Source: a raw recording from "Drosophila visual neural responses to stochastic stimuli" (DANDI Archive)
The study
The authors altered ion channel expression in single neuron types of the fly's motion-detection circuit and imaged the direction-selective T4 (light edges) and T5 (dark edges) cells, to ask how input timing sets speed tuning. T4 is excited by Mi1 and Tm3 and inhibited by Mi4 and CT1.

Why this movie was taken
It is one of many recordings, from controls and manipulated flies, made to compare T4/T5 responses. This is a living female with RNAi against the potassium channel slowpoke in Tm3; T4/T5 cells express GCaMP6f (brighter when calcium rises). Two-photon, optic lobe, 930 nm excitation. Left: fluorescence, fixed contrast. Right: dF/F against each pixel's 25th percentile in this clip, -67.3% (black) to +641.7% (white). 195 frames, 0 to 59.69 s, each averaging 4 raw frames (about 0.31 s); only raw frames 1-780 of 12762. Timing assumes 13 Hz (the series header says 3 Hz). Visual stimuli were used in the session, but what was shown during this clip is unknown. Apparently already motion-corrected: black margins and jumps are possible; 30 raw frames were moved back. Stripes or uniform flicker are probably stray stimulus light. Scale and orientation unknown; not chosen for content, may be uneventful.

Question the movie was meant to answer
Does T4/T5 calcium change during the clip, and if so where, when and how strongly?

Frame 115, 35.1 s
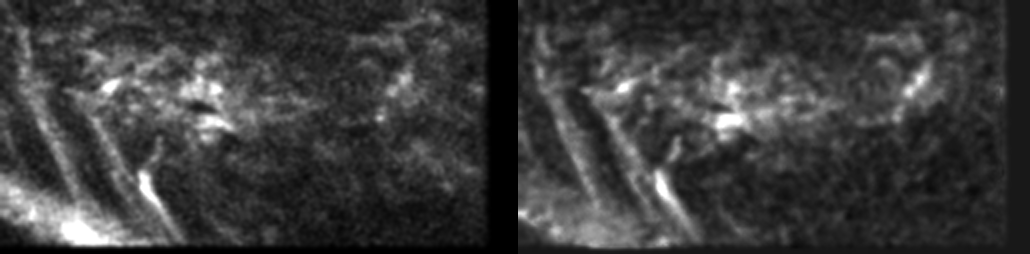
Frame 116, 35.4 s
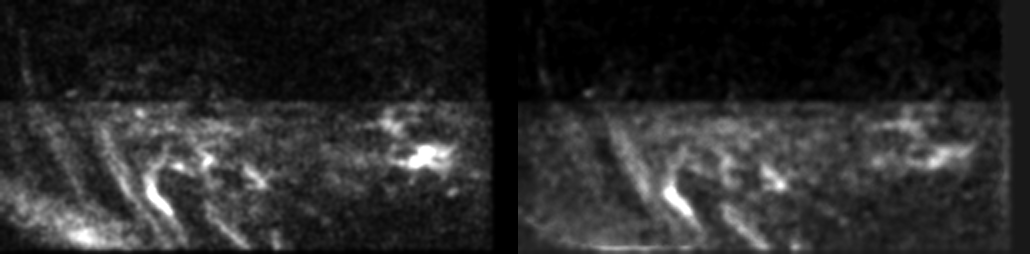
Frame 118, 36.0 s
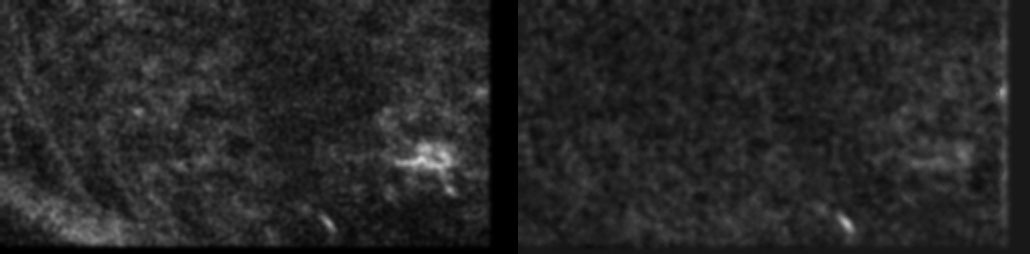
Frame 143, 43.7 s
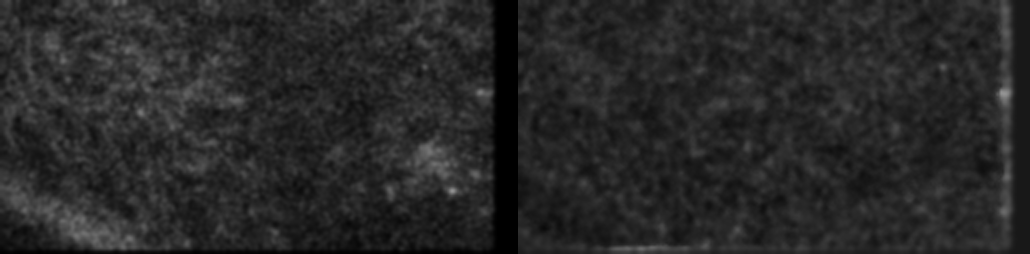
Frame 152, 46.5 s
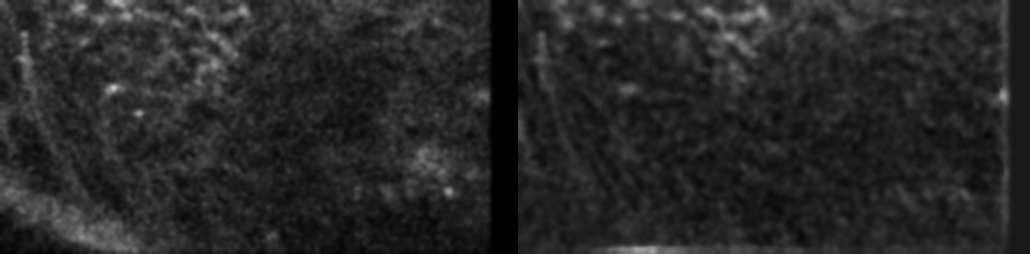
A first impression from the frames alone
The middle tissue joins only the sweeps running from the upper to the lower edge, whichever way the background changes. Seen: the middle rises by about 115-120% over its surroundings near 35.1 and 47.1 s, and at 47.4 s beads run through it. Near 11.4, 23.7 and 59.4 s, when the sweep runs the other way, it stays near rest although both flanks are active. Both downward sweeps recruit it, one with a rising and one with a falling background. Established: T4 and T5 cells of one preferred direction share a lobula plate layer. Inference: this strip may be such a layer, so direction tuning would appear as the response moving between strips across the field, independent of polarity. The notes mention the middle in single waves but do not draw this contrast. It rests on two sweeps against three (the last cut short by the end of the clip), and a slow drift of the plane is a possible confound.

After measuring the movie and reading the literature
A strip of fly brain prefers one direction
In one fly's motion-vision centre, part of a dim middle strip responded about two to three times more strongly on the two occasions when activity swept down the image than on the three when it swept up, as expected for the known layers that each signal one direction of motion.

A fly sorts visual motion by direction. T4 cells carry light edges and T5 cells dark edges, and terminals of both enter one of four lobula-plate layers according to preferred direction (PMC5582866). Is a dim strip in this movie such a layer?

What cannot be tested comes first. There is no stimulus log, scale or anatomical marker, so edge polarity, true direction and layer number are inferred. The source paper could not be opened. This is one fly and five sweeps, the last cut short.

The contrast is real. In both of two downward sweeps the left half of the middle strip peaked higher, dF/F 1.81 and 1.20, than in all three upward ones, 0.65, 0.53 and 0.53. The right half follows more weakly, 1.3 times for light and 2.2 for dark. The neighbouring neuropil, averaged, had no preference. The strip is not silent on upward sweeps, as the reader implied; it responds less.

Could processing have made it? Motion correction blanked the top of some bright frames, each frame averages four raw ones, and stray light shifts the background. In rows never blanked, down exceeded up in 8 of 9 bins for light and 7 of 9 for dark in the left half, and summed responses agree for the four complete sweeps. The summed light contrast is smaller, 1.5 times, and without background subtraction the truncated fifth sweep comes close to the third in sum, though not in peak. The plane also drifts slowly, with correlation falling to 0.74; steady drift does not predict the weak peak on sweep five.

Pixel maps show bands of opposite preference side by side. The light map predicts the dark map, r 0.46, a value reached by none of 957 shifted maps. Four of five other flies pass the same test, including both driver controls, so the knockdown is not required. The fifth, 15982850, does not (p 0.056). The downward-preferring zone holds its sign on dark edges in 83% of pixels here. Its partner is weaker: 64% here, 57% and 56% in two other flies, and its fifth-sweep test failed here and in 15982432.

The best reading is the reader's own, at about 90%: a lobula-plate layer of T4/T5 terminals beside an oppositely tuned one. Unequal edges or order effects may contribute.

It is not new. The nearest paper opened, PMC5047565, maps direction-specific sublayers in the same terminals and calls that previously reported. The record's abstract does not mention the strip. What remains is a clean, expected example of textbook organisation.

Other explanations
1. Slow focus drift, ~4%. For: quiet-epoch images decorrelate from the second epoch, r 0.94 to 0.74 by the end; middle alone 0.74; lateral shifts within about 1.5 displayed px; near-neuropil and middle baselines fall over the clip. Against: sweep 5 peaks low again; sign pattern repeats in other flies.
2. Motion-correction loss, frame averaging or stray light, ~2%. Against: effect survives in never-blanked rows, in summed as well as peak response, with three background choices for sweeps 1-4, and with background rising or falling.
3. Different position, contrast or speed of upward and downward edges, or adaptation by order, ~6% as sole cause. For: stimulus unknown, order fixed. Against: near neuropil responds about equally to both directions and adjoining zones prefer opposite ones.
4. Out-of-focus light from flanks, ~2% as main cause. May explain the upward residue, but on sweep 4 the left-middle exceeds the near neuropil (dF/F 1.20 vs 0.88).

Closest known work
Nearest, PMC5047565 (passages opened): two-photon imaging of T4/T5 terminals in the lobula plate; each cardinal direction activates a specific sublayer, 'as previously reported'. Same: direction-specific adjacent layers in the same terminals. Differs: gratings, GCaMP5, known stimulus. Left as new: nothing of principle, only another fly and genotype.
PMC5582866 (passages opened): T4 and T5 project by preferred direction to layers 1 front-to-back, 2 back-to-front, 3 up, 4 down, citing Maisak et al. 2013; T4 for brightness increments, T5 for decrements. Same: the reader's explanation. Differs: local spot stimuli.
PMC10522332 (passages opened): T4/T5 imaging at 930 nm, regions called T4- or T5-dominant by light versus dark edges; no layer map in the passages read.
PMC6361130, PMC7240302 (abstracts only): four subtypes with subtype-specific axon layers.

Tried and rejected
Blanked rows: rejected with rows 126-200. Brief peaks from 4-frame averaging: summed responses keep the sign for sweeps 1-4. Background change: three background choices keep the sign for sweeps 1-4, but with no subtraction the sum for truncated sweep 5 is inflated. Registration: quiet-epoch shifts within about 1.5 displayed px. Chance match of light and dark maps: rejected here by shift null. Silence of the middle on upward sweeps: rejected. Assigning layer 3 or 4: not possible without orientation or log.

